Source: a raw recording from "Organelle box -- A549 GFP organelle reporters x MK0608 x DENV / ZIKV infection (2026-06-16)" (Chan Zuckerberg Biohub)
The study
Live A549 human lung adenocarcinoma cells carry one GFP organelle marker and one mCherry virus reporter. Wells combine MK-0608, an inhibitor of viral genome replication, or DMSO vehicle with infection or no infection.

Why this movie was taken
It is one of 16 fields from the Zika virus plus 30 µM MK-0608 well, part of a systematic collection and not chosen for an event. Fields of one well may overlap and are not independent replicates. Top left: GFP-TOMM20 (mitochondrial outer membrane), maximum projection that may miss part of the cells' depth. Top right: label-free phase, one plane. Bottom left: mCherry pAL17, a ZIKV translocation sensor; from general knowledge, such sensors are anchored in the endoplasmic reticulum and move into the nucleus once cut by the viral protease. Bottom right: merge, GFP green, mCherry magenta. Four frames, at 0, 6, 12 and 18 h after the first; filming began a few hours after virus was added, dose not given. 0.353 µm per pixel. Gamma 0.7, fixed contrast; bright parts can saturate. No bleaching, drift or focus correction. Cells can move, divide or detach unseen between frames.

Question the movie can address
Where is the sensor signal, and how do mitochondria and cells look, over 18 h with virus and drug?

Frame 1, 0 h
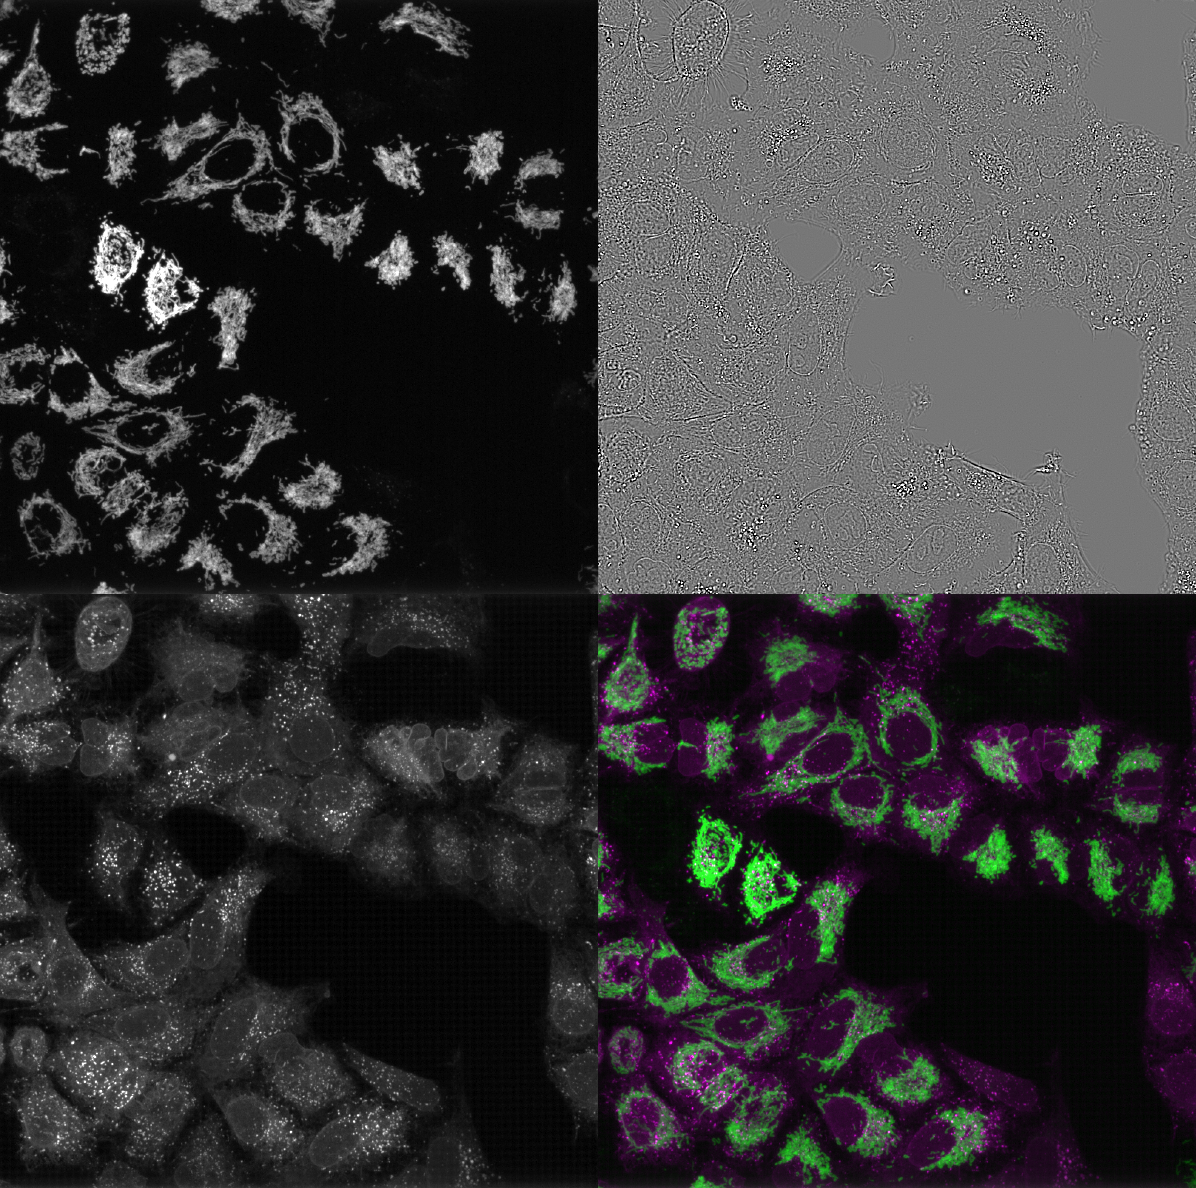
These A549 lung epithelial cells have met Zika virus in the presence of a replication inhibitor. Normally an incoming ZIKV genome is translated at the ER into a polyprotein that the viral NS2B-NS3 protease helps cut, and the NS5 polymerase then copies the genome, multiplying viral protein. MK-0608, a nucleoside analogue, should block that copying, leaving only what the incoming genomes can make. The pAL17 sensor reads out protease activity: once cut free of the ER, its mCherry should gather in the nucleus. TOMM20 reports mitochondrial shape and placement, so the movie asks whether the sensor stays put and the cells stay healthy.

At this first time point, I see no clear sign of protease activity. The sensor fills the cytoplasm and collects in bright puncta, while nuclei stand out no more than in uninfected cells and some show a faint rim, as expected for ER continuous with the nuclear envelope. Uninfected cells carry similar puncta, so these are not a sign of infection; they may be sensor aggregates or lysosomes. Mitochondria form tubular networks that ring the nucleus or cap one side of it. Two neighbours carry much more GFP-TOMM20, probably expression differences. Several cells already have lobed nuclei. Most cells are spread in a sheet around open gaps, but some patches that look empty in fluorescence are covered by cells with almost no sensor and only traces of GFP-TOMM20. One rounded cell has fine retraction fibres, short mitochondria and a central zone that excludes the sensor, so it is probably in mitosis.

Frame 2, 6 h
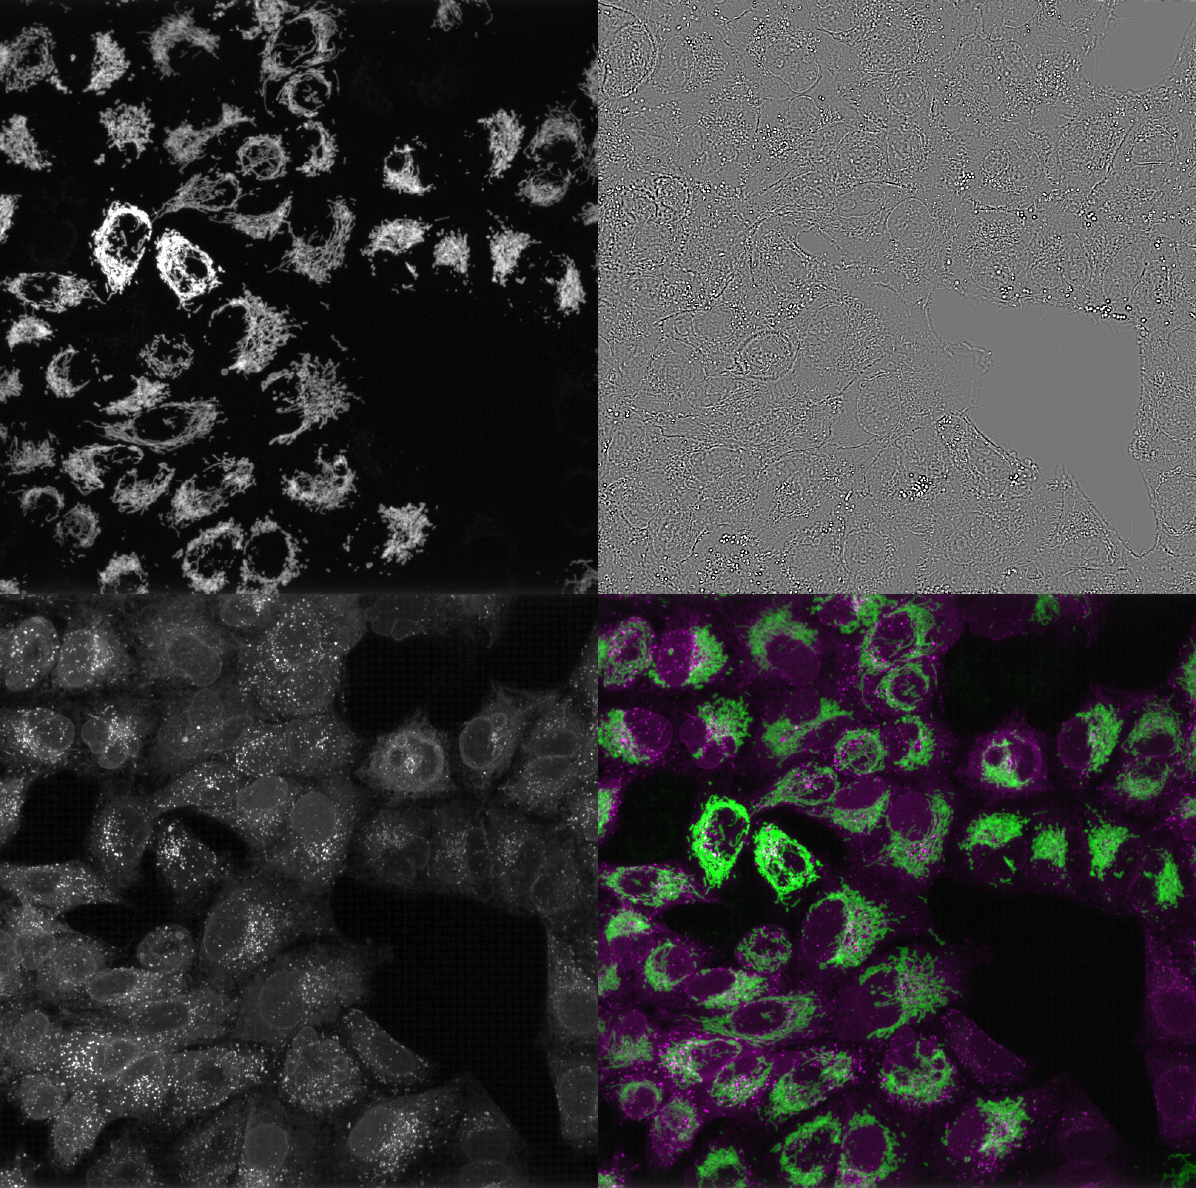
The cells are still migrating and spreading: the sheet has advanced into the large central gap, whose open area in the field falls from about 5,400 to 3,100 µm², and has narrowed the smaller ones, which argues against severe early toxicity from virus or drug. Mitochondria remain tubular, with no general fragmentation. In cells along the gap they fan out more loosely, as expected when a cell flattens, and the two strong GFP-TOMM20 expressers are still side by side with intact networks.

The sensor remains largely cytoplasmic. A few nuclei look modestly brighter than the cytoplasm around them, but so do nuclei in uninfected cells given the same drug, so this is not yet evidence of cleavage; a thick cell centre would look the same. The puncta sit beside the nucleus in several cells, as they already did in some at 0 h and do in uninfected cells. That position suits lysosomes, which often gather there, but does not identify them. Cells continue to enter division: one cell in the left part of the sheet has rounded up, with a ring of mitochondria around a centre that excludes the sensor, probably in mitosis. The fate of the cell that was round at 0 h cannot be traced across the six-hour gap.

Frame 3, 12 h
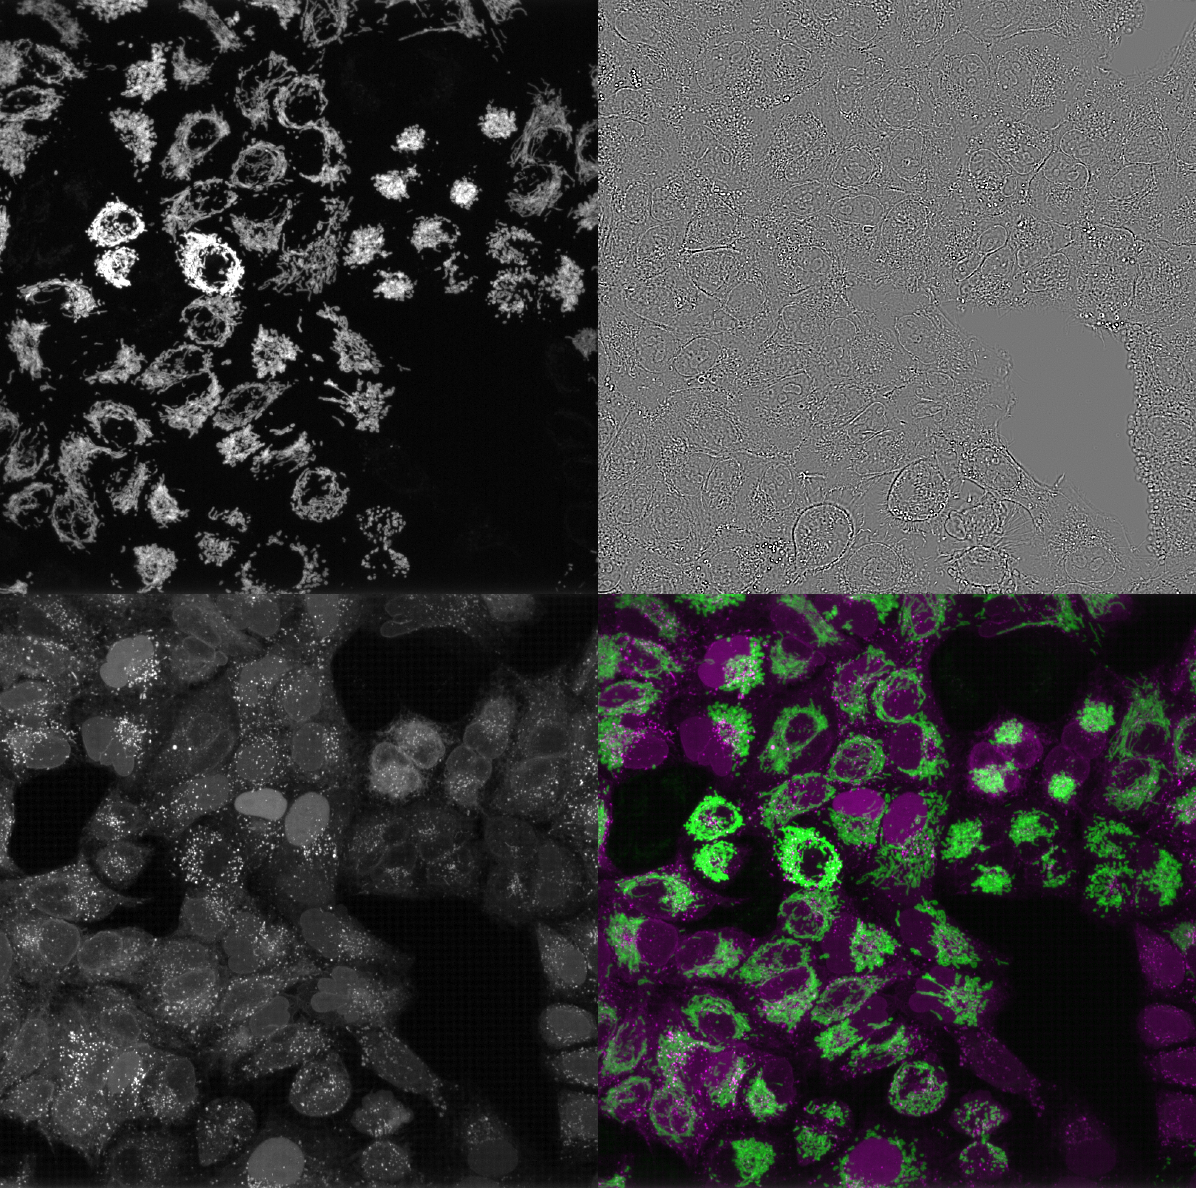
Viral protease is now probably cutting the sensor in a minority of cells, whose nuclei fill with mCherry. Two neighbours had nuclei only about 1.2 to 1.3 times as bright as their surroundings at 6 h; the ratio is now above 3, and a few others stand out elsewhere. Thickness alone would not explain this, and ordinary reporter turnover is unlikely, since uninfected cells, with or without the drug, show no such nuclei at this time. Infected cells given only vehicle already have roughly two to five times as many clearly nuclear cells per field, so release appears delayed with MK-0608. Protease could have built up from incoming genomes, or some replication may have escaped the drug. Most cells have not clearly released the sensor.

The cells are also proliferating. One strong GFP-TOMM20 expresser has apparently divided into two smaller ones, and cells beside the sensor-poor upper patch have given way to close pairs with compact mitochondria. Near the lower gap, two rounded lobes of short mitochondria meet at a narrow neck, probably late cytokinesis, when mitochondria are normally fragmented; other rounded cells nearby may also be dividing. The two bright-nucleus neighbours keep filamentous mitochondria, though some gap-edge cells now have shorter ones. The sheet still advances into the large gap, now about 2,400 µm².

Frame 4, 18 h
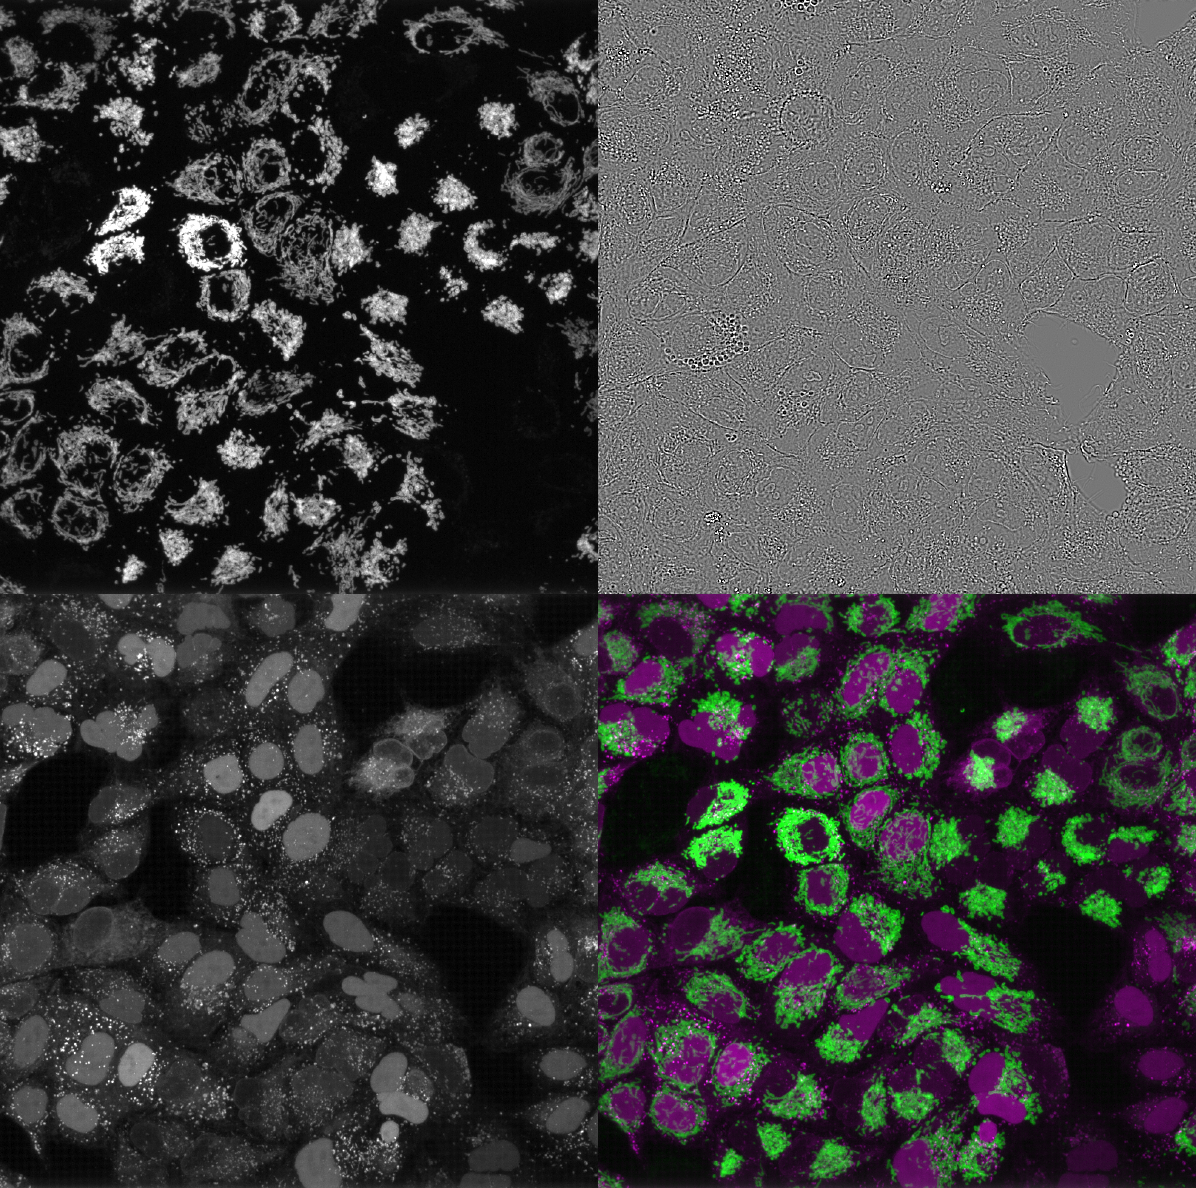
The sensor is now released into the nucleus in many cells rather than a few: about 30 nuclei clearly outshine their surroundings, against about 10 at 12 h. In the two early responders the nucleus has gained signal while the cytoplasm has dimmed since 6 h, the paired change expected from cleavage at the ER. Uninfected cells at this time, with or without the drug, show almost none of this, so ordinary reporter turnover is not a likely cause. The spread is uneven: some cells beside the sensor-poor upper patch keep a cytoplasmic sensor with nuclear rims, and the strong GFP-TOMM20 expressers still lack clearly bright nuclei. Infected cells on vehicle alone had reached a similar state by 12 h, so MK-0608 appears to delay release here without preventing it. A late rise fits some replication escaping the drug; slow accumulation of protease and cleaved mCherry from incoming genomes is also possible.

The two early responders keep long, filamentous mitochondria, so sensor relocation has not brought network collapse. Compact or shorter mitochondria elsewhere do not track nuclear signal consistently, and drug-treated uninfected cells also include compact forms. The sheet has nearly closed the large gap, to roughly a tenth of its area at 0 h, so cells remain motile and attached. One cell now has a prominent belt of vesicles in phase, possibly vacuoles or lipid droplets, but its nucleus is not brighter than its cytoplasm, so I would not attribute this to virus.

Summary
Incoming Zika genomes are translated at the ER, where viral protease can cut the sensor and free its mCherry to enter the nucleus. MK-0608 should stop the polymerase from copying genomes, but not this first translation. At 0 h the A549 cells held the sensor in cytoplasm and puncta, with faint nuclear rims and tubular mitochondria around or beside the nucleus. At 6 h nuclei still looked like those of uninfected cells, and by 12 h a minority, led by two neighbours, had nuclei that clearly outshone their cytoplasm. By 18 h about 30 cells had done the same, while some beside a sensor-poor patch of cells had not. Uninfected cells filmed alongside showed almost no such change, so infection, not reporter turnover, is the likely cause. Infected cells on vehicle got there about one frame earlier. Cells meanwhile kept migrating, nearly closing the large gap, and apparently divided, with probable mitoses and a late cytokinesis at 12 h. Mitochondria varied from filamentous to compact, without general collapse. The sensor therefore probably reports late, uneven protease activity in living cells, from replication escaping the drug, incoming genomes, or both.

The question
The movie answers the descriptive question clearly, and the other wells narrow the cause. The sensor is mainly cytoplasmic at 0 and 6 h, distinctly nuclear in a minority at 12 h, and nuclear in many at 18 h. Mitochondria stay largely networked, with compact or shorter forms that do not consistently track the sensor and also occur without virus. Cells stay attached and crowd the field, without widespread death. A related ER-anchored protease reporter likewise moved to the nucleus from about 8 h after dengue infection and not in uninfected cells (PMC9640912). At 12 h two drug-treated fields had about 11 and 5 clearly nuclear cells and two vehicle fields 27 and 21; at 18 h, 33 and 17 against 32 and 33. This suggests a delay more than a block, but each condition is one well. The same drug at 11 µM almost abolished Zika antigen in other work (PMC4862633), so release at 30 µM is unexpected; drug timing, virus dose and A549 drug activation could matter. Viral RNA measurements and replicate wells would separate escape from first-round translation.

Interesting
1. The two clear early responders at 12 h are neighbours. They were already separate, spread cells at 0 h, so they may be older sisters, may have met similar amounts of virus, or may match by chance; confidence is low. Frequent imaging with lineage tracking, compared with random cell pairs, would test this.

2. Some nuclei are lobed, and at 18 h one in the lower sheet has a small bright satellite body, possibly a micronucleus from faulty division. Lobed nuclei are already present at 0 h and also occur in uninfected cells, so ordinary A549 chromosomal instability is the stronger explanation. I am fairly sure of the shapes, not the cause of the satellite. DNA and lamin staining across all four conditions would test this.

3. Cells at the right margin have little detectable GFP-TOMM20, yet their nuclei hold the sensor by 18 h, several already modestly at 12 h. Strong marker expression is thus unnecessary for relocation. The strong expressers' weak nuclear signal may hint at interference, but there are very few of them. Other cells carry almost no sensor, so their infection cannot be read at all. Scoring nuclear ratio against GFP across fields, with viral NS3 staining, would test this.

